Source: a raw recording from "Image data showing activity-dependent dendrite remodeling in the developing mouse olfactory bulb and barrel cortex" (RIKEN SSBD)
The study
The archive collects two-photon calcium imaging of the mouse olfactory bulb in the first postnatal week, when mitral cells prune their primary dendrites to a single glomerulus. Most recordings image mitral/tufted cells; some are odour trials, with or without tetanus toxin in the sensory neurons.

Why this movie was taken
The record does not say; it is the one recording of the sensory axons, rather than mitral/tufted cells. An awake, head-fixed P4 mouse expresses the calcium sensor GCaMP3 in olfactory sensory neurons; the glomerular layer is imaged in vivo. No stimulus is recorded. Left: fluorescence (grey, lightly smoothed, gamma 0.7). Right: dF/F of the same field, black (0 or less) through purple and orange to pale yellow (0.3 or more), against a running 120 s median, which can hide slow changes. One plane, 233 x 151 µm, 0.99 µm per pixel; 600 frames, 0.964 s apart, each the mean of 2 scans, covering 0 to 579 s of a 964 s file. No motion or bleaching correction: movement and focus drift change both panels, and fine speckle is noise. Dendrites and remodeling cannot be seen.

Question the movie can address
Without a recorded stimulus, does the calcium signal in sensory axons change over time, and if so where and when?

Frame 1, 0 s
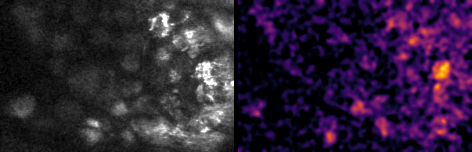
Olfactory sensory neurons in the nose send their axons across the bulb surface, where axons carrying the same odorant receptor converge into glomeruli and excite mitral and tufted cells through glutamate. Spikes open calcium channels in the axon terminals, and GCaMP3 brightens as it binds the calcium that drives release. The sensor is slow, so it reports bursts rather than single spikes. At P4 glomeruli are still maturing while mitral cells, unseen here, prune their dendrites. With no recorded stimulus, the movie asks whether this input fluctuates anyway; ambient odour or sniffing airflow could still contribute in an awake pup.

The labelled axons are concentrated on one side of the field, as bright, knotted tufts about 20 µm across, probably terminal arbors in developing glomeruli, beside streaky bundles that resemble incoming nerve fibres. Dimmer round patches may be glomeruli partly out of the focal plane. One tuft stands clearly above its baseline, with dF/F approaching 0.3 across most of its width, as expected if co-converging axons are active together. Weaker rises sit on a few round patches and bundles, while much of the sparsely labelled region is near baseline. A single frame cannot separate activity from drift or early bleaching, so the test is whether this tuft falls and rises independently of its neighbours.

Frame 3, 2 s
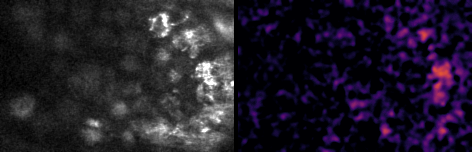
The axon tuft keeps a raised calcium signal through these two seconds, at a lower level than at first. Its dF/F falls from nearly 0.3 to roughly 0.2 within the first second and then holds. Much of that drop is probably not the tuft's own: most patches and even the sparsely labelled region dim over the same second, which fits early bleaching or a small focus shift better than every axon falling quiet together.

What remains is more local. The tuft and the arbor directly beside it stay above baseline while most neighbours approach it. GCaMP3 typically decays over about a second or less after a burst, so a lasting rise would suggest continued firing in these axons, or calcium clearing slowly from their terminals. Gradual bleaching or drift in this bright tuft could look the same. The arbors keep their shape and position, so obvious sideways movement is not the cause. A clear independent rise has yet to appear.

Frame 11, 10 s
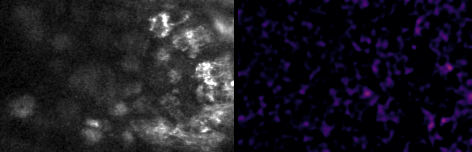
The axon tuft and the arbor beside it lose their raised calcium signal, returning close to their usual level by 9 to 10 s. Most of the fall comes early: dF/F drops from about 0.2 to roughly 0.1 by 5 s, then fades unevenly into the noise. The axons themselves keep their shape and position, so the arbors have not visibly moved or withdrawn.

A fall over several seconds is slower than GCaMP3 alone would produce after a single burst. If it is neural, the sensory axons probably tapered their firing, or their terminals cleared built-up calcium slowly, and glutamate release onto mitral and tufted cells would be expected to decline too. However, the weaker signals in neighbouring arbors also fade, so early bleaching or settling focus remains at least as likely. One spot in the nearby fibre bundle flickers above baseline, too small and brief to count as a burst. An independent rise is still missing.

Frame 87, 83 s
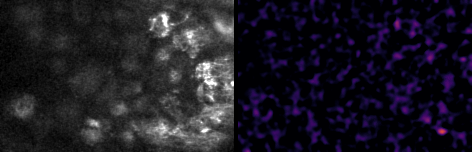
The sensory axons stay mostly quiet over these 73 s: at the sampled moments, no arbor brightens across its whole width, as expected if many co-converging axons fired together. Bursts lasting a second or two could fall between these moments.

What persists is much smaller. From about 46 s, a spot a few micrometres wide in the fibre bundle is repeatedly above baseline, reaching roughly 0.2, and is still bright at 83 s. Calcium could be staying raised or recurring in one axon or a small fascicle, but a bright segment drifting into focus would look the same. The tuft with the thin side branch also has a weak patch at 22 s, then a stronger spot on its margin at 46 s that weakens and shifts by 83 s. Changes confined to an edge fit slight movement or refocusing better than shared firing. Without a clear transient, spontaneous input to mitral and tufted cells remains undemonstrated.

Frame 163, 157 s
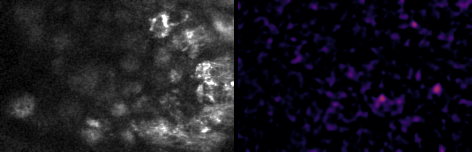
Sensory axons at a few separate sites may be starting to show weak, brief activity, each at a different time. At 96 s a faint dF/F rise covers part of a broad, dim patch in the sparsely labelled region. At 131 to 132 s another covers much of the isolated round patch, probably a glomerulus, for about two seconds. At 157 s a weak, broken ring about 30 µm across, with one stronger spot, appears beside the mesh-like arbor.

Co-converging axons firing together could raise calcium across one glomerulus while others stay quiet. But these rises are mostly near 0.1, barely above noise, so they are candidates rather than clear transients.

A slower change runs underneath, hidden in dF/F by the running baseline. Since the first 40 s the isolated round patch has brightened by about a quarter, while the frayed arbor on the other side of the field has dimmed by about a tenth. Opposite trends at opposite sides fit slow drift in depth or tilt better than calcium, although slowly rising resting calcium in one glomerulus is possible. The fibre-bundle spot is gone by 96 s, and other small spots sit on sharp edges, where slight movement is the likelier cause.

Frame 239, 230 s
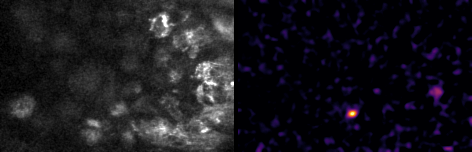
A few sensory axons at one site have probably begun to raise their calcium repeatedly. A spot about 5 µm across, on the margin of a small round patch below the sparsely labelled region, is steady until about 158 s. It then brightens unevenly to some 60% above its resting fluorescence by 171 to 178 s and falls back within about 5 s. It rises briefly near 212 s, and is up again from about 225 s before jumping beyond dF/F 0.3 at 230 s. The rest of the patch stays flat and the tissue shifts by less than 0.3 µm, so this looks like one terminal or a small fascicle rather than co-converging axons firing together.

In cortical neurons GCaMP3 loses half its signal in about 0.2 s after a short spike train (PMC3465963), so rises lasting many seconds would need repeated firing or calcium that clears slowly. A bright process moving in and out of focus at this point is not excluded.

The broken ring beside the mesh-like arbor is gone by 169 s, leaving it a weak candidate. A fainter spot at the tip of the fibre bundle appears at 181 and 193 s, then disappears. Another, on a knotted tuft's margin, is raised at both 157 and 230 s, where slight movement remains likely.

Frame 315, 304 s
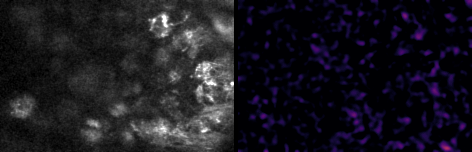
The axons at the margin of the small round patch keep their raised calcium until about 237 s, then lose it over roughly four seconds, reaching rest by 241 s. A smooth fall at a fixed place favours calcium over a passing bright object, and its slowness suggests firing that tapers or calcium that clears slowly. The same spot rises briefly at 250 s, partly from about 280 to 290 s, and from 292 s climbs to some 70% above rest near 300 s; it is still partly raised at 304 s. The rest of that patch does not follow, so activity looks confined to one terminal or a small fascicle.

The axons of the isolated round patch show fainter rises at 238 and 268 s, each across much of the patch and lasting two or three seconds. That is how a brief shared burst in one glomerulus could look, though they barely exceed noise.

In the tuft with the thin side branch, dF/F reaches about 0.2 over some 20 µm at 254 s, but only for a single frame, about a second. A short shared burst or a momentary focus shift would look the same. At 243 s a much fainter rise, near 0.1, spans a dim round patch and disappears. The knotted tuft's margin brightens again at 279 and 291 s, where recurrence on an edge suggests movement.

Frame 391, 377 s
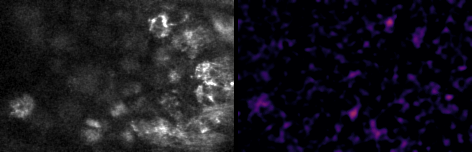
The axons at one margin of the small round patch below the sparsely labelled region, active since about 160 s, now give the best evidence for recurring calcium activity. Their fluorescence roughly doubles from rest at 309 to 330 s, again at 340 to 353 s and again at 358 to 377 s, returning to rest between. These plateaus last 10 to 20 s and come back to the same 5 µm, while the rest of the patch stays flat and the tissue drifts by less than half a micrometre. Repeated firing of one terminal or a small fascicle, or slow local calcium release, would fit. dF/F understates the later plateaus because they lift the running baseline.

The isolated round patch rises across much of its width at 318 to 322 s, and more faintly near 377 s. Surrounding tissue stays quiet, as shared firing within one glomerulus would predict.

Movement or refocusing looks likelier elsewhere. The tuft with the thin side branch brightens at its upper edge at 328 s, its lower edge at 340 s and its side at 377 s, while the branch fades from focus. A point beyond the tuft exceeds 0.3 at 353 s and is gone by 364 s; it is too isolated to attribute to co-converging axons. The frayed arbor's faint, broad rise at 377 s could be shared firing or a focus shift.

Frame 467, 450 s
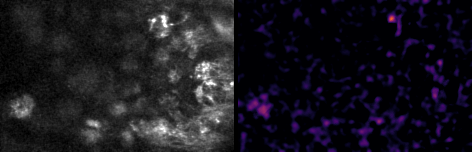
Sensory axons at two sites are probably active on their own schedules. The spot on the small round patch's margin stays raised to about 383 s, then rises again at 388 to 395 s, 410 to 413 s and 416 to 431 s, roughly doubling near 422 s, and is quiet by 438 s. It keeps recurring at the same place without its neighbours, which fits repeated activity in one terminal or a small fascicle.

The isolated round patch, probably a glomerulus, rises across much of its width at 424 s, falls back within a few seconds, then rises again from 435 s. It reaches about 0.2 at 439 s, fades by 446 s and spreads patchily over about 20 µm at 450 s. Co-converging axons firing together in short bursts would fit and would probably raise glutamate release within that glomerulus alone. Confidence is limited because the patch's fluorescence is now some 80% above that of the first 40 s and its texture is sharper, while the frayed arbor has lost more than a quarter. Slow refocusing is therefore changing this patch too, although it should not cause rises lasting seconds.

Elsewhere movement looks likelier: one knotted tuft shows a hollow ring at 438 s that soon breaks up, and the side-branched tuft brightens along its edges. A spot at the fibre bundle's tip reaches about 0.3 at 399 s, briefly.

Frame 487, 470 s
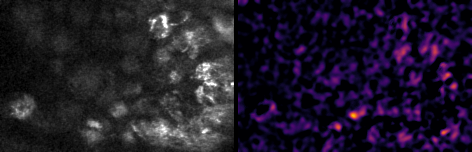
The axons of a dim round patch just below the side-branched tuft, probably a small or partly out-of-focus glomerulus, may fire together briefly. A faint rise at 453 s broadens over the patch and toward the frayed arbor at 457 s. It peaks near 0.25 at 460 to 461 s across about 15 to 20 µm, most of the patch, then shrinks through 463 s and is weak by 467 s. A rise this broad and local fits co-converging axons, and it peaks before the tissue measurably slides. The fall, slower than GCaMP3 decay alone, would suggest firing that tapers, although a slow local focus change could mimic it.

The isolated round patch stays unevenly raised, fading near 457 s and spreading again by 459 and 465 s, so fluctuating activity fits better than one steady rise. The spot on the small round patch's margin, quiet since 438 s, rises again at 468 to 470 s to some 70% above rest.

The tissue itself begins to slide sideways at about 463 s, by roughly 0.7 µm by 470 s. At 470 s many arbors and the sparsely labelled tissue rise, with the strongest spots on patch edges, so movement or refocusing is likelier than the axons all firing together.

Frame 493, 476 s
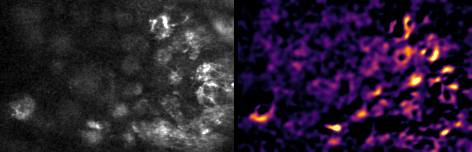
The tissue is probably shifting and refocusing beneath the objective, rather than its sensory axons all firing together. The arbors have slid about 1.4 µm from their earlier position by 476 s, half of that since 470 s. From about 472 s, arbors across the field brighten in step, and by 474 to 476 s many spots exceed 0.3. The isolated round patch shows why: a ring at 472 s becomes a crescent along one margin while the opposite side falls below baseline, as displacement would produce and uniform terminal calcium would not. Dark borders beside the knotted tufts and fibre bundle fit too, and faint patches in the sparsely labelled region sharpen slightly. In an awake pup, small body movements or slow brain displacement could do this.

The dim patch below the side-branched tuft becomes a hollow ring, which refocusing explains better than shared firing. Its broader rise at 460 s came before the slide, so it remains a separate, weak candidate. One small round patch near the knotted tufts brightens across about 10 µm, climbing steadily from 473 s. Calcium may contribute there, but its neighbours' timing makes that unprovable.

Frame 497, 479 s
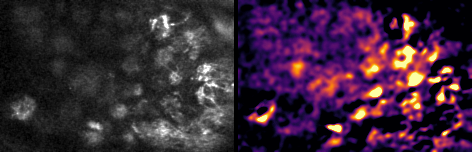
The tissue is probably still moving through the focal plane, now faster, so this is not good evidence that the sensory axons are firing together. Little changes until about 477 s, then over the last two seconds several small patches spread beyond dF/F 0.3 and dim, broad patches in the sparsely labelled region rise as well. At the same time, a bright segment of the fibre bundle fades, and tissue beyond the side-branched tuft and around the isolated round patch falls below baseline. Gains and losses side by side fit a change of depth or tilt.

The small round patch near the knotted tufts, left open earlier, now resolves into a finer ring of bright points with a thin process. Sharper axon structure favours refocusing there, though added calcium cannot be excluded. The dim patch below the side-branched tuft strengthens around a core still near baseline, again unlike a uniform rise in its terminals. The broad rise could hide real, shared input, but this interval cannot separate it from movement.

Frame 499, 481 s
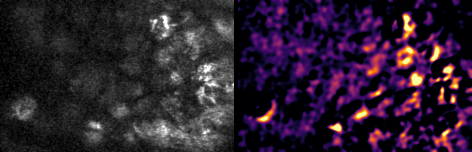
The sensory axons lose much of the broad signal rise within a single second, most likely because the tissue has slipped partly back in depth. It has not slid back sideways: the arbors are displaced by nearly 2 µm, slightly more than at 479 s. By 480 s the sparsely labelled region falls toward baseline, and most small patches shrink or weaken together. The arbors lose structure as well as brightness: the small round patch near the knotted tufts blurs its bright points, the thin side branch fades, and another small patch nearly vanishes. Falling calcium would dim axons without blurring them, although this image is noisier than its neighbours, as a single scan would be, which also hides fine detail.

The isolated round patch keeps its crescent along one margin, as lasting sideways displacement predicts, and the small patch near the knotted tufts still exceeds 0.3. GCaMP3 could also fall this fast after a burst, so brief shared input, perhaps with a sniff, remains possible beneath the movement. The 481 s frame is an exact repeat of 480 s, so the apparent plateau says nothing about continuing activity.

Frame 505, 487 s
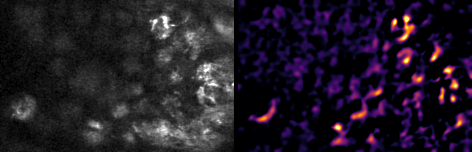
The tissue is probably sliding slowly back while any calcium rise shared by the sensory axons fades. The arbors are displaced by nearly 2 µm at 482 s and by about 1.7 µm at 487 s, so most of the sideways shift remains. The image is held from 480 to 482 s, so the drop seen at 483 s spans up to three seconds: the sparsely labelled region falls toward baseline and many patches weaken with it, then the decline is slow and uneven. The isolated round patch keeps its crescent along the same margin throughout. Terminals firing together would not stay bright for six seconds along one edge only, so displacement relative to the running baseline fits better.

The small round patch near the knotted tufts shrinks from above 0.3 across most of its width to a weaker, smaller spot by 487 s. Tapering firing or slow calcium clearance could contribute, but its neighbours decline as well. The dim patch below the side-branched tuft dips at 485 s and partly recovers around a hollow ring, too close to flicker and edge effects to count as a new burst. The bright strip along one field edge at 482 s overlies the repeated image, so it is an acquisition fault rather than activity.

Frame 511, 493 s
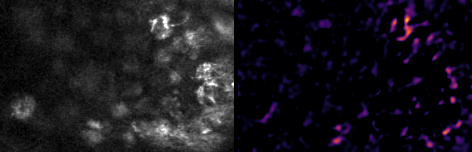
The tissue is probably drifting back toward its earlier position, and the sensory axons' raised signal fades with it. The sideways displacement shrinks steadily, from about 1.7 µm at 487 s to 1.3 µm at 493 s. The thin side branch, short and faint at 487 s, is visible again as a curved process from about 489 s, so sharper structure returns while dF/F falls, which suggests that depth recovers first. The crescent on the isolated round patch weakens along the same margin and is nearly gone by 493 s.

Most small patches decline together, fastest to about 489 s and then unevenly. The dim patch below the side-branched tuft loses its ring by 490 s, and the small patch near the knotted tufts fades to roughly 0.1. Calcium clearing from terminals could add to this, but their shared timing favours movement. The side-branched tuft lags, with one spot near 0.3 until 491 s before dropping. That signal follows its brightest segment and edges, where slight displacement counts most, so it does not establish prolonged firing.

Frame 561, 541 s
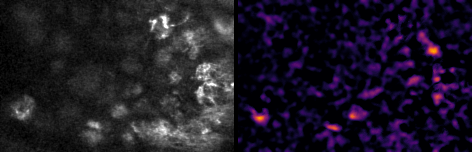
Sensory axons at two sites probably raise their calcium while the tissue lies still. The arbors slide back to within about half a micrometre of their earlier position by 507 s and stay there until about 537 s. Near 512 s the spot on the small round patch's margin rises to more than double its resting fluorescence, its strongest rise yet, and falls back within about 4 s; a weaker one follows at 518 to 522 s. From 511 to 513 s the isolated round patch brightens by about 15%, reaches dF/F near 0.2 patchily over some 20 to 25 µm by 517 s, then fluctuates. With the tissue still, shared firing in one glomerulus is plausible, though local depth change could contribute, and its few most persistent bright points probably include a baseline effect.

That effect explains the knotted tufts. Crescents build from about 503 s along the margins facing the sparsely labelled region, one exceeding 0.3 by 534 s, yet fluorescence there has only returned to its level before the movement. The running baseline now includes many displaced frames, so margins back in place look bright; prolonged firing is not needed.

From 537 s the tissue slides again, and the crescents are largely gone by 541 s. Much of the sparse tissue then rises weakly, with spots below the frayed arbor and along the isolated patch's lower half, so movement is likelier than a field-wide burst of sensory input.

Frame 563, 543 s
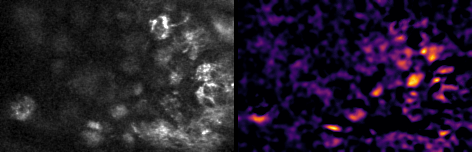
The tissue is probably moving into much the same displaced position as in the 470 s episode, carrying its sensory axons with it. The isolated round patch stays raised along its lower margin while much of the rest falls below baseline. Narrow strips strengthen on the small patches and knotted tufts beside dark gaps, and the dim patch below the side-branched tuft again forms a ring around a low core. Such an edge pattern fits displacement better than field-wide firing.

The small round patch near the knotted tufts is the best candidate for added calcium: dF/F climbs steadily from about 0.15 to nearly 0.3 across some 15 µm. Co-converging axons firing repeatedly could do this, but what seems to be the same patch also rose during the earlier movement. The frayed arbor's rise is less uniform, splitting into spots before broadening. Shared input linked to the pup's movement or sniffing remains possible, but cannot be separated here.

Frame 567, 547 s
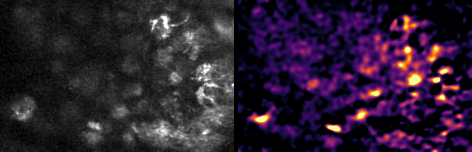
The tissue has probably slid most of the way into the displaced position of the 470 s episode and is now changing depth or tilt, so the sensory axons' stronger signal is poor evidence of shared firing. Sideways the arbors move only about 0.3 µm between 543 and 547 s, yet the field-wide signal nearly doubles. From 543 to 546 s the gains are uneven and mostly on patches already raised. At 547 s many arbors and the dim patches of the sparsely labelled region rise together, while dark gaps persist beside the knotted tufts and side-branched tuft.

The small round patch near the knotted tufts now exceeds 0.3 across most of its width. A thin process also becomes visible beside it, as at 479 s, so refocusing explains this rise better than added calcium, although calcium is not excluded. The isolated round patch strengthens only along its lower margin, and the dim patch below the side-branched tuft keeps a low core between brighter spots. Uniform terminal calcium would fill both. Sniffing or a body movement could still drive real input alongside the shift.

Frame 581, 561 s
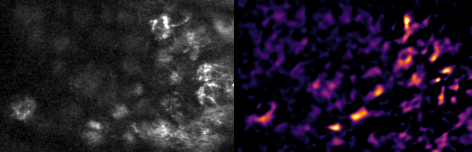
The tissue is probably slipping back in depth while still displaced sideways by about 2 µm, so the broad rise across its sensory axons fades before the edge signals do. The rise peaks around 550 s, when dim patches throughout the sparsely labelled region reach 0.1 to 0.2, then falls steadily, to about half by 557 s. The earlier episode also peaked roughly 15 s after its sideways slide began, so a recurring body movement or slow brain displacement could underlie both.

The small round patch near the knotted tufts falls from above 0.3 to roughly 0.2 between 552 and 554 s, and loses its sharp points and thin process. Falling calcium could contribute, but would not blur axons.

The isolated round patch keeps its lower crescent, weaker by 561 s, and narrow strips persist on the knotted and side-branched tufts. The dim patch below the side-branched tuft partly fills at 552 s, then regains its low core, too brief to count as shared firing. The small patch below the sparse region brightens at its margin at 548 to 551 s and 557 to 561 s, where its recurrently active spot lies, but displaced tissue makes those rises hard to attribute. Real input during the movement remains possible but unproven.

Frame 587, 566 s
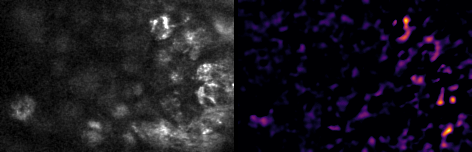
The tissue is probably changing depth or tilt while most of its sideways displacement remains, so the sensory axons' remaining signal fades. The arbors move sideways by only about 0.2 µm between 561 and 566 s, yet the sparsely labelled region falls to a third of its signal. The isolated round patch's lower crescent halves between 564 and 566 s, leaving weak spots. Since displacement has barely changed, depth is the likelier cause there too. Focus supports this: the thin side branch fades to a short remnant by 566 s, just as sharp points appear in the fibre bundle, one near 0.3. Opposite changes in axon sharpness favour refocusing over new firing.

The small round patch near the knotted tufts briefly breaks from this decline. A part about 10 µm across climbs from about 0.2 to 0.3 by 563 s, then drops at 564 s while most neighbours hold or weaken. A short shared burst in its terminals could do this, but the patch has been sensitive to movement throughout, so it remains only a candidate.

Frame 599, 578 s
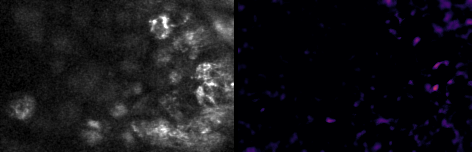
The tissue slides part of the way back, and the sensory axons end the movie near or below their running baseline. The arbors are displaced by about 1.7 µm at 566 s and still by about 1 µm at 578 s, so the return is incomplete, and whole-field fluorescence is about 12% lower than before the first movement. The signal falls fastest between 566 and 570 s. The small round patch near the knotted tufts weakens by 568 s and is at baseline by 570 s, and the isolated round patch is quiet by about 572 s. The thin side branch reappears from 568 s, at first with a dF/F streak along it, while the fibre bundle's sharp points fade more slowly, until about 576 s. These opposite changes reverse those of 566 s, so they fit refocusing rather than firing that stops.

By 576 to 578 s weak spots and a thin arc appear on the knotted tufts' margins facing the sparse region. Margins sliding back against a baseline full of displaced frames would look this way without renewed drift or firing.

Overall, the axonal signal does change over time. The best local candidate is the spot on the small round patch's margin, which rises repeatedly from 160 s; the isolated round patch is the best candidate for shared activity. The largest, field-wide rises are probably mostly movement.

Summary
Olfactory sensory axons carrying the same receptor converge into glomeruli. When they fire, calcium enters their terminals and drives glutamate release onto mitral and tufted cells; GCaMP3 reports that calcium. Here the labelled arbors kept their overall arrangement for 579 s and most stayed near baseline. A tuft raised at 0 s fell within 10 s, along with weaker signals elsewhere, so early bleaching or settling focus may explain it.

The clearest local signal is a spot about 5 µm across on the margin of a small round patch. It was steady until 158 s, then rose at least ten times (including 171 to 178, 230 to 237, 309 to 330, 358 to 383, 416 to 431 and near 512 s), often roughly doubling, while the rest of its patch stayed flat. The isolated round patch, probably a glomerulus, showed rises lasting a few seconds across much of its width (320, 424 and 439 s, and fluctuating to 465 s), with another rise from 512 s. It also brightened slowly by about 80% between the first 40 s and 445 s, which slow refocusing probably explains. Field-wide rises at 470 to 493 s and 541 to 570 s came as the tissue slid about 2 µm and changed focus, so movement probably dominated.

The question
Yes, with limits. The signal from sensory axons does change without a recorded stimulus, and at one spot the change is strong, recurrent and not explained by measured sideways movement. It is confined to about 5 µm, so it is local activity rather than a glomerulus firing together. Weaker candidates for shared activity are the isolated round patch and the dim patch below the side-branched tuft, which peaked at 460 s, before the slide began. The largest rises, near 479 and 550 s, are poor evidence: the isolated patch brightened along one edge while its opposite side fell below baseline. Edge crescents at 503 to 537 s reflect a running baseline that included displaced frames. A review of neonatal imaging reports spontaneous activity in mitral cells but not in sensory neurons (PMC11873734), so shared spontaneous input here needs stronger evidence. Ambient odour or airflow was not excluded.

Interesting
1. The margin spot rose repeatedly for 5 to 25 s from 160 s, staying in place to within about 0.3 µm before the first movement. One terminal or small fascicle may have recurrent calcium, from repeated firing or slow local release, independent of its neighbours. Confidence is moderate; a motile process entering focus is the main alternative. A calcium-insensitive second fluorophore and faster imaging at several depths would separate these, and silencing the axons would test whether firing is needed.

2. The isolated round patch rose in bursts lasting seconds while surrounding tissue stayed quiet. Its co-converging axons may fire together. Confidence is low to moderate, because the same patch was slowly coming into focus. Motion-corrected volumetric imaging would test this; blocking nasal airflow would test its source.

3. The two field-wide episodes began about 70 s apart, and each peaked roughly 15 s after the tissue started to slide. A recurring body movement or brain displacement is likely (high confidence for movement, low for its cause); accompanying sensory input is a guess. Recording breathing and body movement alongside two-colour imaging would separate them.

